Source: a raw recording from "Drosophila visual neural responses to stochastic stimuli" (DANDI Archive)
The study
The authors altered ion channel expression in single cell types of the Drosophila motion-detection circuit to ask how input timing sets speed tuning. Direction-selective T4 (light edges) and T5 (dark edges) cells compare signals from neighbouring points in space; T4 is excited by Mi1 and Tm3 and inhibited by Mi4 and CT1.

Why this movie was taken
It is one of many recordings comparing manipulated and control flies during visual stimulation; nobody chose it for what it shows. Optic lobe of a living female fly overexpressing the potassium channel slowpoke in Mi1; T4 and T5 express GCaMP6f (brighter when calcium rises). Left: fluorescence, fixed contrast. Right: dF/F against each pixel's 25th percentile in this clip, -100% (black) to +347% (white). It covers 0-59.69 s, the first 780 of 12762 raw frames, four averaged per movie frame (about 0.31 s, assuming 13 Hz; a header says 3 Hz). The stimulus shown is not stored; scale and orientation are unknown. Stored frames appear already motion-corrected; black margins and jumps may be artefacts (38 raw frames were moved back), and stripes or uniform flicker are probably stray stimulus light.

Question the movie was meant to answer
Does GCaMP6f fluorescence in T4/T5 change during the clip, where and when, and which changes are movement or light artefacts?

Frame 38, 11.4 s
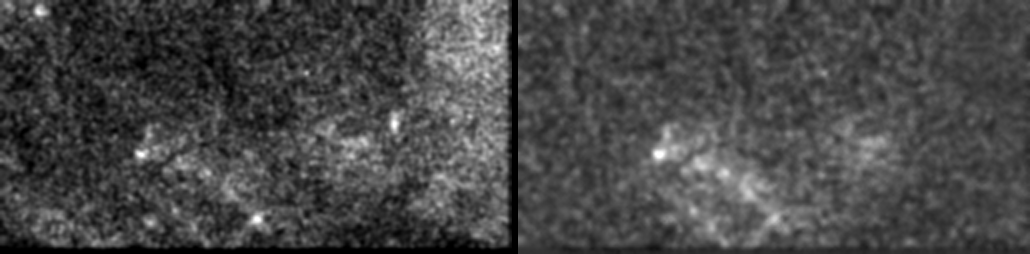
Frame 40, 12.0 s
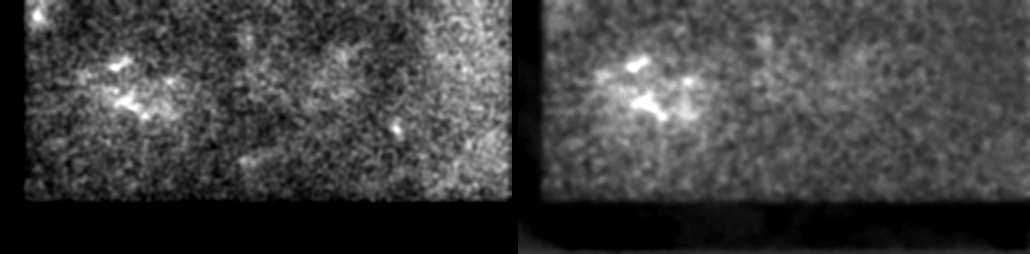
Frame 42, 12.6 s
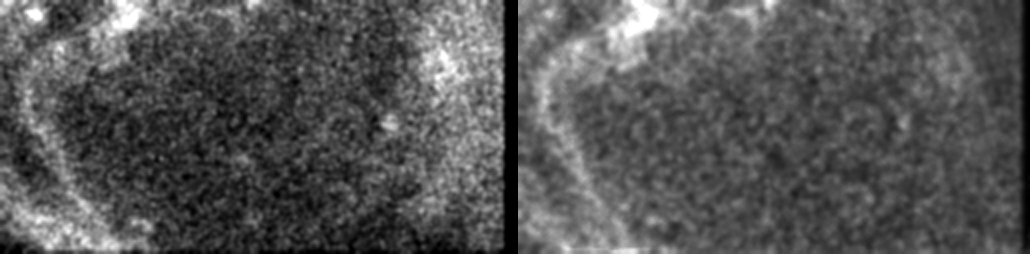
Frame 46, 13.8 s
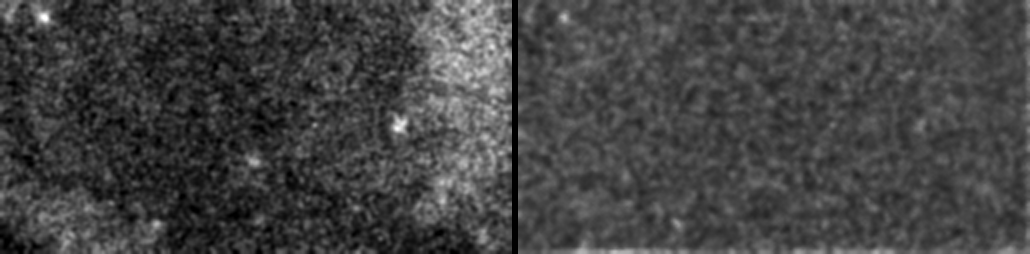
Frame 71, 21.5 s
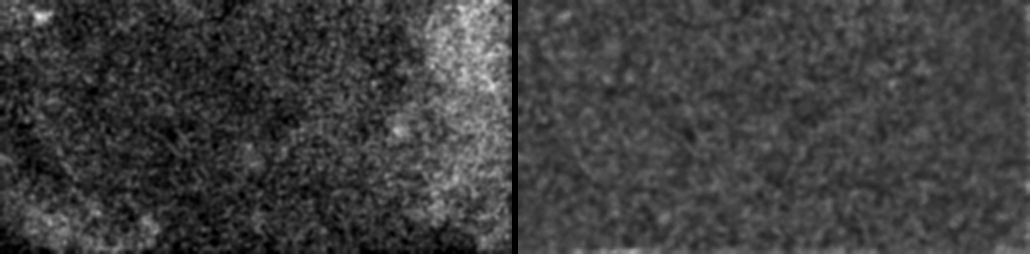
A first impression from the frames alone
A second, fainter zone sweeps in parallel with the main T4/T5 track. Frames: in every sweep a dimmer patch near the dense neuropil accompanies the main cluster (11.4-12.0, 23.7-24.3, 34.2-34.8, 47.7 and 59.7 s). By eye it moves the same way as the main cluster: toward the upper border in the first sweep, toward the lower border in the third. Its path also looks displaced between the two directions. The notes treat it as extra branches of the same cells. Established: T4/T5 have separate dendritic and axon-terminal maps, and the lobula plate has several layers. Inference: the plane may cut two retinotopic maps, for example terminals and dendrites, or two layer groups. If so, one recording could compare dendritic and axonal calcium.

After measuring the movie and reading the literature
Second motion-responsive zone sweeps beside the main one
As a moving pattern crosses the fly's view, a faint second patch sweeps in step with the main one; it is not stray light, and is most likely another known layer of motion-detecting nerve endings, though which structure it is was not tested directly.

What could not be tested comes first: the stimulus, scale, a structural stack and raw 13 Hz frames are missing, so the identity of the second zone is inferred. One later test also went against my first reading: the zone is not direction-neutral.

T4 and T5 cells send terminals to four stacked lobula-plate layers, one preferred direction per layer, each a map of visual space (PMC5582866). Is the faint patch beside the main track a second map, scattered light, or dendrites?

The patch is real. It lights in 5 of 5 sweeps, three upward and two downward, even when only nearly complete frames are used (best z 8-24). In 29 of 31 frames it is separated from the main patch by a clear dip. It moves with its own gradient at 18-22 px per frame in 4 of 4 complete sweeps, and its strength relative to the main track ranges from 0.26 to 1.27. Light around the main patch decays before rising again at the second zone. Scatter and image shift are unlikely. Averaging four frames smears about 20 px along the sweep but cannot make a gap across it.

The "displaced path" belongs to the main track, which is two neighbouring stripes with opposite preferences (+0.64, -0.59). The faint zone stays at the same x. It sits 8-15 px to one side along the sweep in both directions, mainly a tilt of the map and not a fixed delay.

Repeats are partial. In rec_15982925, two clean opponent stripes are followed by a gap and a third stripe that sweeps in 2 of 4 sweeps. In rec_15982677 the zone responds to the two down sweeps only. In rec_15982923 it is absent although the main stripes are clear. Two other movies have different planes.

The likeliest explanation (about 65%) is another terminal layer or layer pair in the same plane as an opponent pair. Against it, the zone shares the direction bias of its neighbouring stripe in 3 of 3 responding flies, and that stripe explains up to 73% of its variance. It could therefore be a further part of that sheet (about 20%). Dendrites are less likely (about 10%): the zone lies beyond the stripes from the fibres in 2925, and the strong bias in 2677 does not suit mixed dendrites. This clip gives no basis for comparing dendritic and axonal calcium.

Layered retinotopy is established (PMC5582866, PMC5047565, PMC8769539). The source paper could not be opened. Little is new here beyond a useful caution: regions drawn on such recordings may mix zones with different direction preferences.

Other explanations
1. C is a further part of the B sheet (same layer folded or tilted, or branches of the same cells) - about 20%. For: same direction bias as B in 3 of 3 flies; B explains up to 73% of C. Against: gap in 29 of 31 frames; C responds in both up sweeps here (z 17.4, 8.4) and in 2925 s2, where B prefers down; C outlasts main in f155-156.
2. Dendrites in M10 or Lo1, the reader's suggestion - about 10%. For: mixed subtypes would give responses in both directions. Against: C lies beyond A and B from the fibre tract in 2925, while the chiasm separates dendritic neuropils from the lobula plate (PMC6797552); strong bias in 2677 does not suit mixed dendrites. No usable lag at 0.31 s per frame.
3. Scattered or out-of-focus light - under 3%. Against: light near the main peak falls to 4-14 by 40-50 px in f39 before rising at C, while bright main patches in f82 and f149 give no such bump; changing ratio.
4. Image shift or stray stimulus light - under 2%. Against: full-view frames alone give the result in 5 of 5 sweeps; landmark stable; signal local and moving.

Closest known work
Nearest: PMC5582866 (Haag 2017, opened, passages read). Same: T4/T5 labelled in all four lobula-plate layers, one preferred direction per layer, opposite in neighbours; edges also used. Differs: direction selectivity about 0.8 in every layer on its own axis; no parallel-sweep timing in the passages read.
PMC5047565 (opened): four adjacent terminal layers as topographic maps, more than one active for diagonal motion; gratings, no travelling wave.
PMC8769539 (Henning 2022, opened): GCaMP6f in terminals, ON/OFF edges, retinotopic layers A-D, A/B cells tuned to diagonals; tuning maps, not co-sweeping zones.
PMC6797552 (opened): anatomy; dendrites in M10 and Lo1, beyond the chiasm.
Left as new: only that a third zone sweeps in step here, an expected result of known layered retinotopy.

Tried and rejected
Claim that C has no direction preference: dropped; it has B's bias in 3 of 3 flies. Claim of a full repeat in 2925: dropped; an earlier s3 fit included bottom rows where B runs into C, and excluding them leaves 2 of 4 sweeps. Fixed lag between zones: not claimed, since the offset is mainly a tilt and is smaller than one frame's travel. Opponent sub-stripes inside C: none found, while the same index finds A and B. Halo test: finds a bump where C is visible and none where it is absent. Third-zone fit in 2923: no sweep, while the same method finds its A and B.

